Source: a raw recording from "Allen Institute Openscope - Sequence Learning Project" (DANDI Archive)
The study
Head-fixed mice on a running wheel passively watch three 2 s greyscale natural movie clips (A, B, C) while two-photon microscopy images four visual cortical areas at two depths each. Training repeats A-B-C for 50 min, then gives 20 min of random order. It asks whether cortical neurons come to predict a learned sequence, and whether this is common to several areas.

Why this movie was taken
One of many recordings, not chosen for its content; it may be uneventful. Awake male mouse 703100 (P139, Cux2-CreERT2;Camk2a-tTA;Ai93), anteromedial visual cortex (AM), 254 µm deep, 58 min into a session with two earlier training sessions on record. GCaMP6f in upper-layer excitatory neurons brightens when a cell fires. Left: fluorescence; right: same field as dF/F against each pixel's clip median, 0 to +44%; flickering speckle is noise. 142 frames, about 0.42 s apart (4 raw frames averaged), 0-59.25 s; 1.17 µm pixels; motion-corrected, smoothed. Random-order clips or grey change every 2 s from 0.8 s; grey starts at 12.8, 22.8, 26.8, 28.8, 32.8, 38.8, 48.8 and 58.8 s. Running is 27-40 cm/s, but 7 at 48-51 s and 20 at 51-54 s. Averaging hides fast events; lasting brightness is absent from dF/F.

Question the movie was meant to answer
Which cells, if any, change brightness, when, and is this related to clip, grey screen or running?

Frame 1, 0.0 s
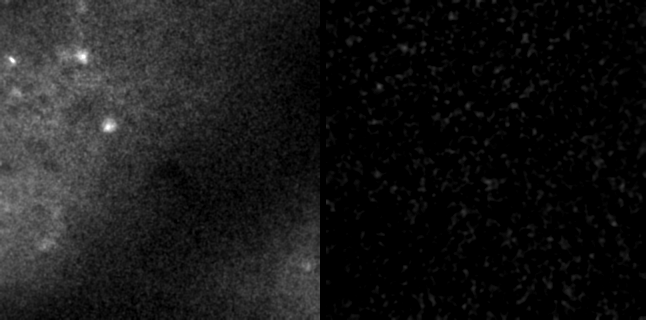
These are excitatory neurons of upper cortical layers in AM, a higher visual area that receives input from primary visual cortex and from other cortical and thalamic sources. When a cell fires, voltage-gated channels admit calcium, which binds GCaMP6f and brightens it within a fraction of a second; the signal then fades as calcium is pumped out. Fluorescence is therefore a delayed, smoothed trace of spiking, and in wide-field imaging of this mouse line most single spikes go undetected [PMC8060029]. The mouse has already been trained on A-B-C, so clips in random order, interrupted by grey, can test whether cells follow the image, its place in the learned sequence, or the loss of visual drive. Running matters too: during visual stimulation, activity in AM has been found to fall on average as running speed rises, with individual cells going either way [PMC8967903].

At the start the mouse is running fast, yet no cell stands clearly above its own median: the dF/F map, including the close-up, holds only scattered speckle. A few compact, steadily bright bodies, probably somata, sit in a hazy neuropil of labelled dendrites and axons, where dark rounded gaps are probably quiet or unlabelled cells or small vessels. Their brightness may reflect high baseline calcium or heavy expression, not firing now. The broad dark band is probably the shadow of a surface vessel, so only strong firing would show there.

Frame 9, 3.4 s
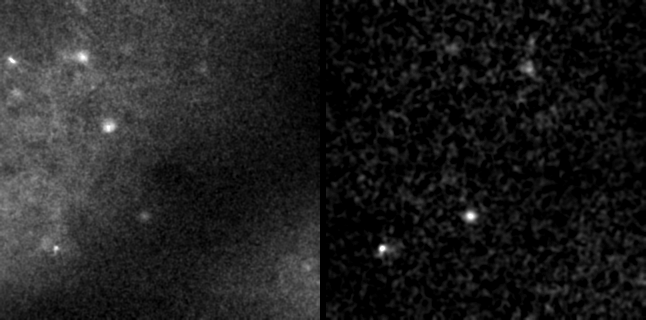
A sparse, shifting set of AM neurons fires in turn, with only a slight field-wide lift at 3.4 s to suggest a shared response. One cell flashes at 0.4 s, before the switch from A to C at 0.8 s, and is near baseline by 1.3 s. Two widely separated cells peak at 1.7 and 2.1 s, about 1 s into C, and have largely faded by 2.9 s. Clip C then repeats. At 3.4 s, about 0.6 s into the repeat, a compact cell in the dark band and a smaller, point-like source beside a steadily bright body rise sharply, having only begun at 2.9 s, and a third cell rises weakly. The small source may be a dendrite or a soma clipped by the focal plane.

These sub-second to one-second transients fit brief spike bursts followed by calcium clearance. The two passes of C mostly recruit different cells, so the image alone does not decide who fires. The exception is the 1.7 s cell, which returns weakly at 3.4 s at nearly the same point in the clip and is the best candidate so far for a response to C. Sustained fast running does not by itself explain the individual timing.

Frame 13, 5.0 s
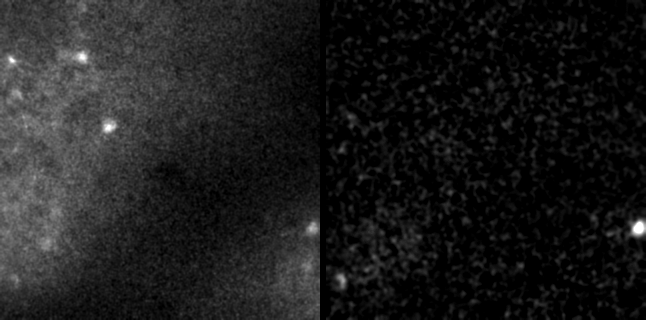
The active set turns over again: the cells firing at 3.4 s go quiet and a different one fires strongly. The compact cell in the dark band has lost about half its signal by 3.8 s and is near baseline by 4.6 s, as expected when spiking stops and calcium is cleared. The point-like source drops sharply within one frame, with a smaller return at 4.2 s. Such fast loss would suit a thin process, where calcium clears quickly, but brief movement out of focus is also possible. A neighbouring cell shows only a weak rise at 3.4-4.2 s.

At 5.0 s a cell at the field's edge fires strongly, while a weaker, partly ring-shaped one rises far away; the ring fits GCaMP6f kept out of the nucleus. The clip changed from C to B at 4.8 s, so an onset response is possible. However, both cells are already faintly up at 4.6 s, and averaging blurs the order, so late-clip or spontaneous firing remains open. Most cells stay quiet despite continued running.

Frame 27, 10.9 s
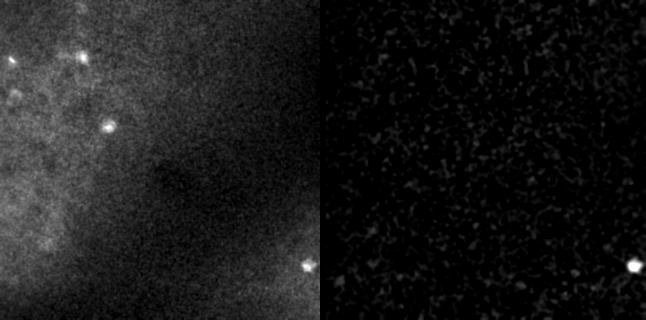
Firing in AM stays sparse and passes between cells, but one earlier cell is now active again. The edge cell's calcium declines at 5.9 s and is largely cleared by 7.1 s; meanwhile, a cell bordering the dark band is weakly active at 5.9 s and quiet by 7.1 s.

At 8.8 s the ring-shaped cell from 5.0 s brightens more strongly, along with nearby neuropil and a string of puncta, probably varicosities or spines on one active process. The cell peaks at 9.2 s and has lost about half its signal by 10.1 s. Both of its events start around a switch to clip B (4.8 and 8.8 s). The neuropil was also faintly up at 5.0 and 7.1 s, so its three rises lie near the switches at 4.8, 6.8 and 8.8 s. That hints at shared onset input, but neither cell nor patch responds when B repeats at 10.8 s: both are quiet at 10.9 s.

At 10.9 s a different cell, about 40 µm from the earlier edge cell, fires strongly. This is so close to the 10.8 s switch that late-clip or spontaneous spiking is as plausible as an onset response. Sustained running explains none of this turnover.

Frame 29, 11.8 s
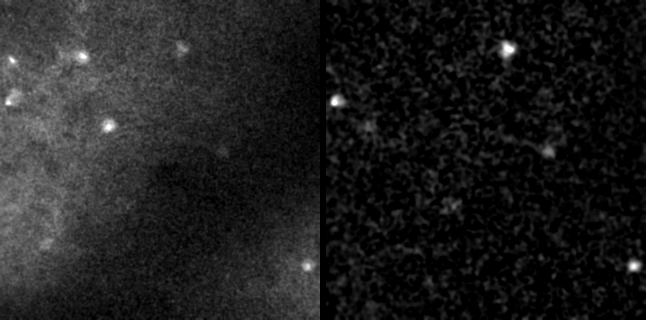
Several AM neurons now overlap in activity during one clip, but they are recruited in succession rather than together. The cell near the field's edge peaks around 11.3 s and is fading by 11.8 s, so its spiking has probably slowed or stopped and calcium clearance now dominates. A distant cell is up at 11.3 s and much brighter at 11.8 s, which points to continued spiking. Only at 11.8 s does a small source beside a bright body at the opposite edge flash; it lies far from the point-like source of 3.4 s and is a different structure. A cell in the dark band rises weakly at the same time, with a faint line leading to it, perhaps its dendrite.

This stagger, about 0.5 to 1 s after B repeats at 10.8 s, suits cells driven by different moments of the clip better than one shared onset burst, though chance spontaneous firing remains possible. The dF/F background also lifts slightly, even in the dark band, so a small field-wide brightness change is as likely as neuropil activity. Grey has not yet begun.

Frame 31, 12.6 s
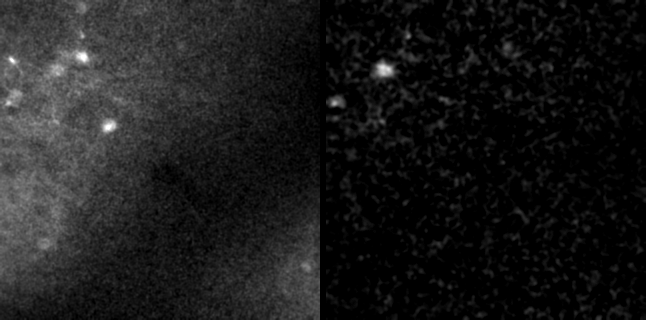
The ensemble turns over again near the clip's end: AM cells active at 11.8 s wind down while another is recruited. The cell near the field's edge is almost back to baseline by 12.2 s. The distant cell and the dark-band cell fade more gradually, and the line leading to the latter is lost, as expected if spiking has stopped and calcium is being cleared.

At 12.6 s a previously quiet soma beside a steadily bright one becomes strongly active, having shown no clear signal at 12.2 s. Grey begins only at 12.8 s, so late-clip or spontaneous spiking is more likely than a response to grey, although averaging may reach that boundary.

The small source at the opposite edge fades slowly and still holds about half its peak at 12.6 s. That pace is like a soma clearing calcium, or like a process that keeps firing for a while.

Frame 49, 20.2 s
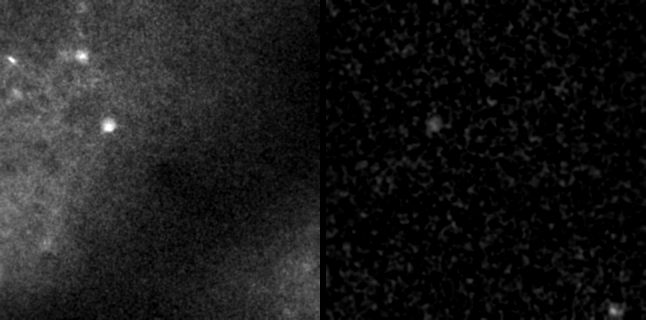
AM keeps firing sparsely through grey, so losing the clip does not silence it. The edge cell that fired at 10.9-11.8 s fires strongly again: it is barely up at 13.0 s and peaks at 13.4 s, within about 0.6 s of grey onset, and is fading by 13.9 s, when a cell at another edge peaks more weakly. The soma active at 12.6 s has almost faded. This could reflect a clip-offset response or spontaneous firing; one grey period cannot tell them apart, and the same cell fired during a clip 2.5 s earlier.

The edge cell is nearly back to baseline by 15.1 s, after C starts. Activity then passes between neighbouring sites in the dark band: one at 15.1 s, another at 16.0-16.4 s, and at 17.2-18.1 s the compact cell from 3.4 s, now in clip A rather than C. The 1.7 s cell returns weakly at 15.5-16.0 s, again about 1 s into C. At 18.9 s none stands out, so the clip switch just before has not yet evoked a visible response.

By 20.2 s a corner cell is active, and a steadily bright soma rises by about a tenth. Its brightness is therefore not entirely fixed; extra spiking is likelier than a focus shift, because the surrounding fine texture does not change. Fast running continues throughout, so it does not explain this turnover.

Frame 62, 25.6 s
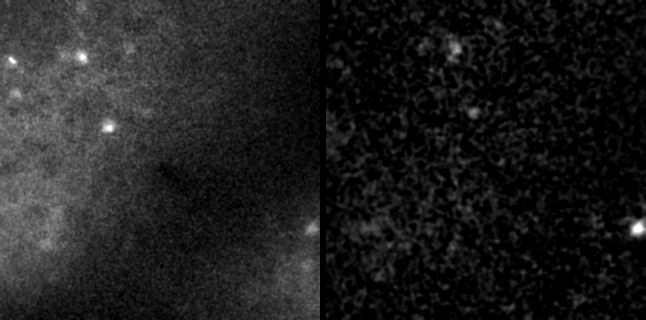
AM shows almost no detectable firing during the last clip before grey, then local activity appears early in the grey period. The corner cell and the steadily bright soma are back near baseline by 21.4-21.9 s, and no cell clearly stands out through 22.7 s despite continued fast running, so neither a clip nor running guarantees visible firing here.

At 23.1 s, about 0.3 s into grey, a small source beyond the dark band rises. By 23.5 s, 0.7 s into grey, a distant patch of neuropil brightens around two or more compact sources, probably somata; one lies at the ring-shaped cell of 5.0 and 8.8 s. At 24.0 s a string of puncta joins them, at the site seen at 8.8 s. By 24.8 s the puncta are fading while a compact source in the patch remains up. This suits local input or dendritic activity accompanying spiking. Because the same patch was up during clips at 8.8 s, its rise in grey weakens my suggestion of shared clip-onset input; an offset response or spontaneous activity is possible.

At 25.6 s, 0.8 s after C starts, the edge cell of 5.0 s fires strongly, and of two distant cells the brighter is the 1.7 s cell. That cell has now risen in four of five presentations of C, always about 0.6-1.2 s in, and in nothing else, which makes a response to this clip likely. The edge cell fired earlier around B onset, so it shows no such preference. The background also lifts slightly after clips return, as weak shared input would produce.

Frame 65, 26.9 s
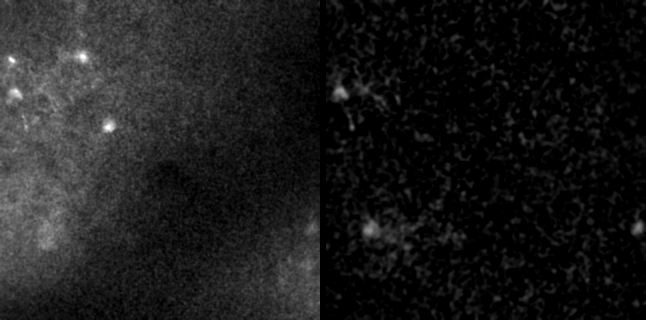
The active set in AM changes over again at the end of this clip. The edge cell beyond the dark band stays strongly up at 26.1 s, then declines and is still above baseline at 26.9 s, which suggests spiking continued for some tenths of a second before calcium clearance took over. The two distant cells fade early. Meanwhile a small source in the dark band is weakly up at 26.1 and 26.5 s.

At 26.9 s a soma at the opposite edge brightens abruptly together with a branching set of fine processes nearby. These are probably its dendrites, filled with calcium by back-propagating spikes, though their connection to the soma is not fully traced. A short process below it lies where the puncta appeared at 8.8 and 24.0 s, so it probably belongs to that recurring process and not to this soma. The neighbouring bright bodies show no similar rise, which argues against a focus shift. The recurring neuropil patch, faintly up at 26.5 s, also strengthens.

Grey began at only 26.8 s, so late-clip or spontaneous firing is at least as likely as a response to it, particularly for the patch, which was rising before the switch.

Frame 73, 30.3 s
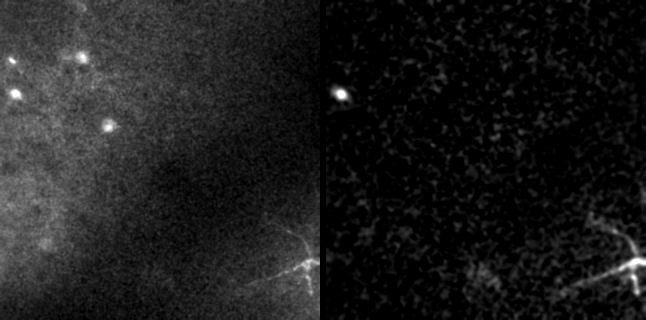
During an extended grey period (two slots, 26.8-30.8 s), two AM neurons become strongly active in turn, so neither needs a clip on the screen. The edge soma from 26.9 s is much brighter at 27.3 s, and its branching processes now visibly join it, which supports my guess that they are its dendrites. They fade by 28.2 s and are nearly lost by 28.6 s, while the soma declines slowly and is still up at 30.3 s. Thin dendrites, with more membrane per volume, clear calcium faster; continued spiking or a very large initial load could prolong the somatic signal.

Near the opposite edge, converging dendrites emerge by 29.8 s and strengthen at 30.3 s. They meet exactly where the soma that fired at 10.9 and 13.4 s lies, so they are probably its dendrites; yet in those events the soma shone without branches, and now the branches shine without a rounded soma. The fine texture of the rest of the field is unchanged, which gives no support to a shift of the whole plane. Dendritic spikes or strong synaptic input to several branches could raise calcium there first. A nearby hazy patch rises weakly, perhaps neuropil. With running still fast, spontaneous firing is as plausible as a grey-related response.

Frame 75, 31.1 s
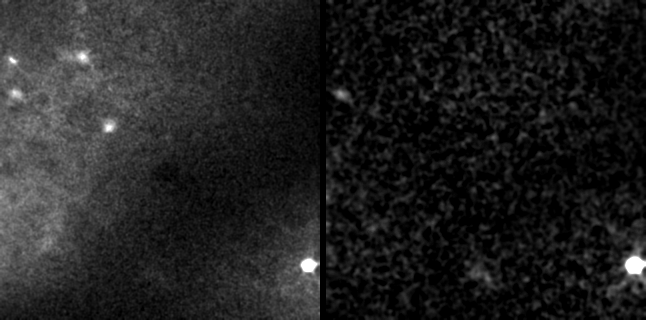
The neuron behind the converging dendrites now shows its cell body: an intensely bright soma appears at 31.1 s exactly where the branches met, while the branches themselves nearly vanish. At 30.7 s the dendrites were strong and there was no rounded soma. Backpropagating spikes would not light dendrites for over a second before the soma. A small axial shift from dendrites to soma would explain a swap within one frame, but the fine texture elsewhere and the steadily bright bodies do not change, so a shift of the whole plane finds no support. The alternative is that calcium rose first in the dendrites, from synaptic drive or dendritic spikes, and a somatic burst followed; rapid dendritic clearance is credible, since the other cell's branches lost most of their signal within one frame at 28.2-28.6 s. Why a somatic burst should leave the dendrites dim is then unexplained, so neither reading is settled.

Clips resumed with A at 30.8 s, but these dendrites were already active in grey, so the soma's appearance is not evidence of a clip response. The dF/F background also lifts briefly across the field, as after earlier returns from grey, so neuropil may get a weak shared onset input. The opposite edge soma fades steadily to a weak signal, consistent with calcium clearance.

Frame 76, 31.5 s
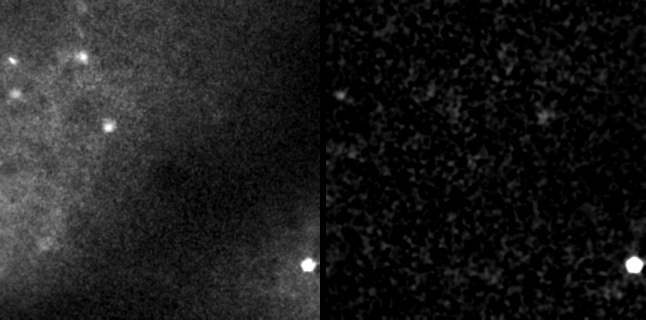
One AM neuron still dominates the field. The soma that appeared at 31.1 s stays at the top of the displayed dF/F range at 31.5 s; its raw fluorescence is only slightly lower, so clearance has barely begun or spiking continues, and clipping may make the soma look larger than it is. The short processes and glow around it weaken, which suits calcium loss from thin neurites. With the clip on for only 0.7 s, this does not show that the image is driving the cell.

The opposite edge soma dims further toward baseline, continuing its slow decline with no sign of renewed firing. A small source above the dark band, barely detectable before, rises weakly. The field-wide lift at 31.1 s has already gone and the rest of the population stays quiet, so the return of the clip during fast running brings at most a brief, weak shared response.

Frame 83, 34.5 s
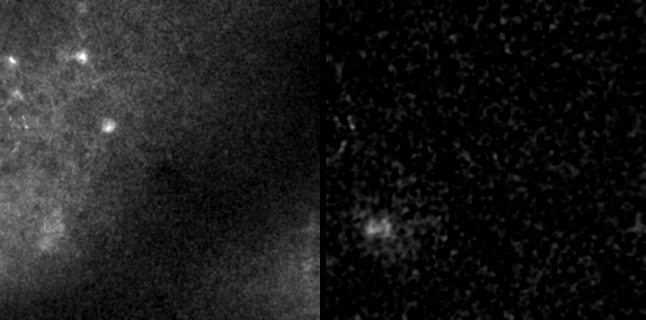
Activity passes between two neighbouring AM cells during the clip, then a separate patch becomes active in grey. The dominant soma begins to fade by 31.9 s, is weak at 32.8 s and has almost gone by 33.6 s. It stays compact as it dims, which suits calcium clearance after spiking stops better than loss of focus. Its neighbour, the edge cell of 5.0 and 25.6 s, starts rising at 31.9 s, over a second into clip A, stays bright through 32.8 s and has mostly faded by 33.6 s. Its firing began before grey, so grey did not trigger it, and it has now fired around three different clips, so it follows no one of them.

From 34.0 s, about 1.2 s into grey, the hazy patch of 8.8 and 24.0 s brightens again and strengthens by 34.5 s, with puncta at the same distant site. At the earlier grey period it began about 0.7 s in, so the delay is not fixed. A delayed offset response is a little more credible, but 8.8 s was not in grey, so recurring spontaneous activity in a shared circuit remains possible. The field's fine texture is unchanged, so a focus shift is an unlikely cause of the broad, growing haze.

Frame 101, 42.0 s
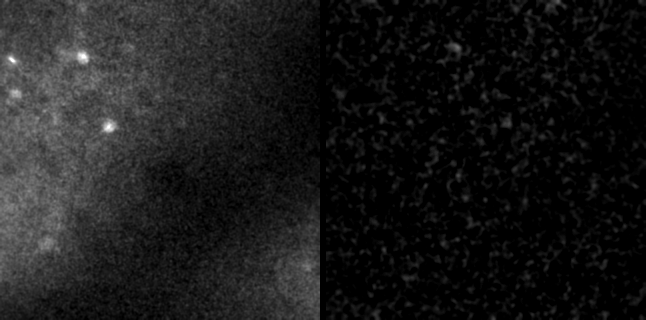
AM stays sparse through two clips, then a more vigorous pair of events appears around a grey period, and clip C again recruits one cell. The hazy patch is fading by 35.7 s and almost gone by 37.0 s, consistent with its input or firing stopping and calcium being cleared. A cell near it rises from 36.1 s, late in clip B, and a distant one at 37.0 s, just after C starts; that second cell also fired in C at 2.1 s. By 37.4 s, 0.6 s into C, the 1.7 s cell is up once more.

A cell bordering the dark band, the one that flashed at 0.4 s in clip A, rises weakly at 38.7 s and strongly by 39.1 s. Grey starts at 38.8 s, between those two, so late-clip firing and a response to grey cannot be separated. The recurring patch and a soma beside it are up at 39.1-39.5 s, 0.3-0.7 s into grey. This modestly strengthens a link between the patch and grey. The soma and haze are quiet by 40.8 s; the other cell dims more slowly and is nearly at baseline by 42.0 s, suggesting a larger or longer burst.

After C returns at 40.8 s, the 1.7 s cell peaks at 41.6 s, as in most presentations of C, and the edge soma from 26.9 s rises more weakly at 41.2-41.6 s. Both are fading at 42.0 s. Running stays fast throughout, so it does not explain the timing.

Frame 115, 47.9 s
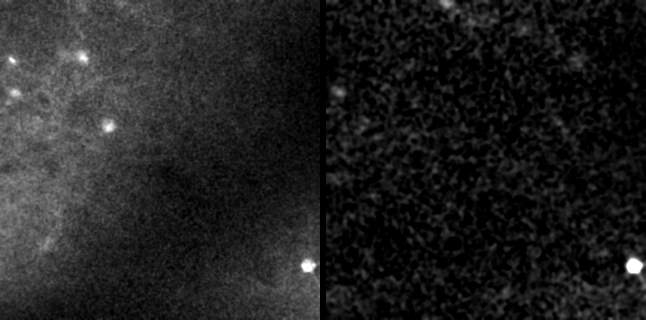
Two AM neurons dominate in turn during these uninterrupted clips. The ring-shaped cell of 5.0 and 8.8 s first rises at 42.9 s, just after A starts, and fades over the next second. The soma near the field's edge, the cell from 26.9 s, is slightly up at 44.1 s, and by 44.5 s it and its branching dendrites are intensely active, as expected if a burst back-propagates into them. The clip changed only at 44.8 s, so the switch did not start its firing. It has now fired in clip and in grey. Its dendrites lose more than half their signal by 45.0 s and the rest by 45.4 s while the soma stays bright and neighbouring bodies hold steady, which favours faster dendritic calcium clearance over defocus; the soma is weak by 47.9 s.

At 47.1 s a dark-band cell rises briefly and an edge cell beyond the band brightens, then strengthens greatly by 47.9 s. It is the neuron of 10.9, 13.4 and 31.1 s, not the neighbour that fired at 25.6 s. B had just repeated at 46.8 s, and this cell's 10.9 s event likewise followed an immediate repeat of B. Two matches could be chance, and the cell also fires in grey. Its rise precedes the marked slowdown at 48 s, so slowing did not trigger it.

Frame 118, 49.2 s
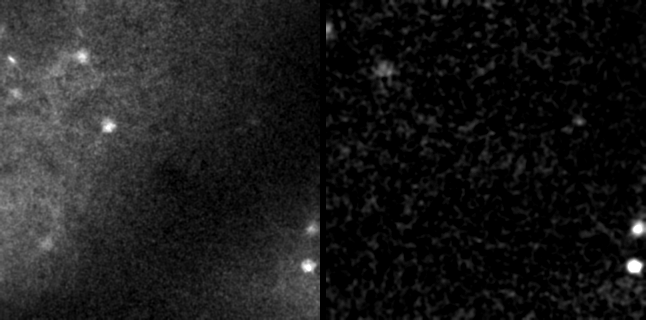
One AM neuron remains heavily calcium-loaded through the clip's end while a neighbour is recruited near the switch to grey. The edge cell beyond the dark band stays at the top of the displayed dF/F range, but its raw fluorescence is slightly lower by 48.7-49.2 s, so its firing has probably slowed and clearance is beginning. The neighbour, the cell of 5.0, 25.6 and 31.9 s, rises faintly at 48.7 s and strongly by 49.2 s. Because grey began at 48.8 s and each frame averages 0.4 s, this could be late-clip firing, a response to grey, or spontaneous firing.

Across the field, a soma beside a steadily bright one lights up at 48.7 s and is already fading at 49.2 s. It is the soma of 12.6 s, and both times it fires about 1.9 s into an immediate repeat of B, just before grey. That could be a response to the end of B, but it stays quiet late in most other B presentations, so chance is not excluded. Running has now dropped to about 7 cm/s, so behavioural state and visual input change almost together and cannot be separated here. The field's fine texture is unchanged, so movement with the slowdown is an unlikely cause of these local rises.

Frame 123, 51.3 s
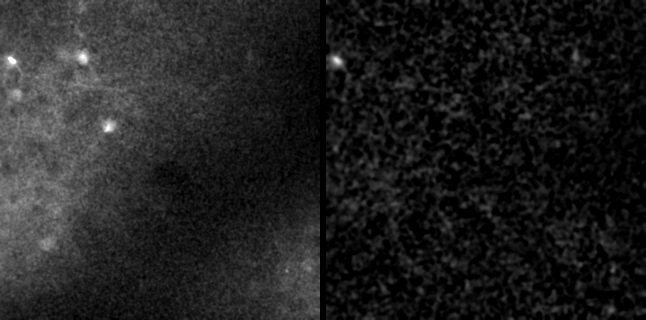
Two neighbouring AM cells beyond the dark band stop firing during grey, and calcium clearance takes them almost to baseline. Both are strongly up at 49.6 s, when the edge cell's raw signal has recovered from its dip at 49.2 s, so it probably fired again within grey. Both drop clearly by 50.0 s, are faint at 50.4 s and have essentially gone by 50.8 s. They fade nearly in step although the edge cell began firing over a second earlier, so the pair may have lost a shared input. The neighbour's brief response leaves an offset response or late-clip firing equally open.

A faint neuropil haze at 50.0 s, 1.2 s into grey, is too weak and brief to strengthen the offset idea. Small sources in the dark band rise weakly at 50.4-50.8 s.

By 51.3 s, a small, steadily bright body near the opposite edge brightens by about a tenth, 0.5 s into clip A. Running also resumes near 51 s, so image and locomotion are confounded. The field lifts slightly at the same time, as after other returns from grey, which suits weak shared input to neuropil; the unchanged fine texture gives no support to a focus shift.

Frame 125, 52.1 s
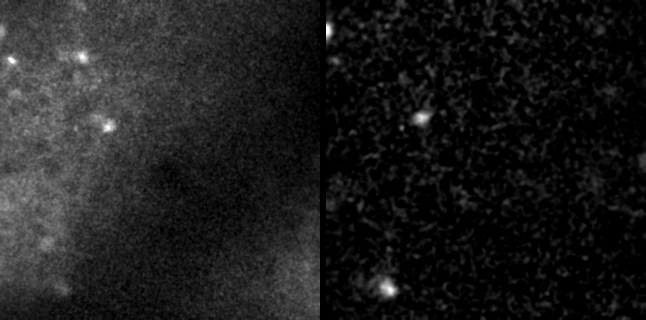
AM recruits several neurons in succession as clip A plays and running partly resumes at about 20 cm/s. At 51.7 s, about 0.9 s into the clip, a soma near the field's border, which also fired in grey at 23.5 s, rises together with a process that leaves it and appears to branch, probably its dendrites filling with calcium from back-propagating spikes. By 52.1 s the soma is brighter but the branches have nearly gone. Faster dendritic clearance could explain this, and the fall of the field-wide background may exaggerate it.

Another soma, cut by the field's edge, is faint at 51.7 s and strong at 52.1 s, when a cell touching a steadily bright body also flares. This is not the soma of 12.6 and 48.7 s, which lies beside a different bright body and stays quiet. The stagger resembles that after 10.8 s and suits cells driven by different clip moments, but renewed locomotion or spontaneous firing could equally be responsible.

The steady body from 51.3 s holds through 51.7 s and has lost only about a quarter of its rise by 52.1 s, a gradual decline that suits calcium in a firing cell better than movement.

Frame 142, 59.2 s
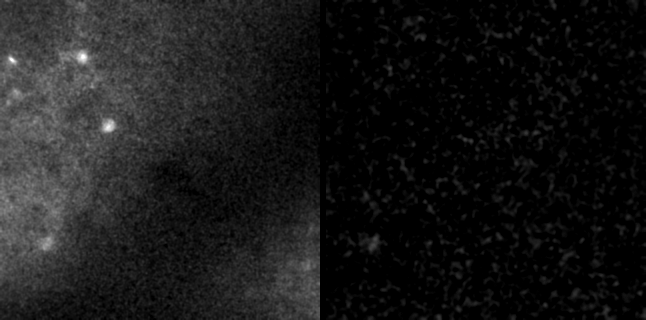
AM winds down to sparse activity as clips continue and fast running returns. The soma cut by the field's edge is still intensely active at 53.4 s, across the 52.8 s switch, so it probably kept firing or carried a large calcium load; by 54.6 s it is quiet. The two cells active with it have nearly cleared by 53.4 s, so their spiking was probably briefer. Modest, scattered sources follow at 54.2 and 55.9 s, then one compact cell rises at 56.7 s, just before the next switch and so late in clip B. It has gone by 58.0 s, when a faint patch appears nearby. The 1.7 s cell, which rose in most earlier presentations of C, is silent after 52.8 s and at most faint after 56.8 s, so its response is not obligatory.

At 59.2 s almost nothing stands out, and grey is only about 0.4 s old, too early to test the rises seen 0.3-1.2 s into earlier grey periods.

Fast running after 54 s brings no broad rise, which weakens renewed locomotion as the driver at 52 s. Over the minute, most of the brightest cells fire in clips and grey alike, while one modest cell rises only in clip C. Three clips repeated six to nine times in a minute can show such a preference but cannot test sequence prediction.

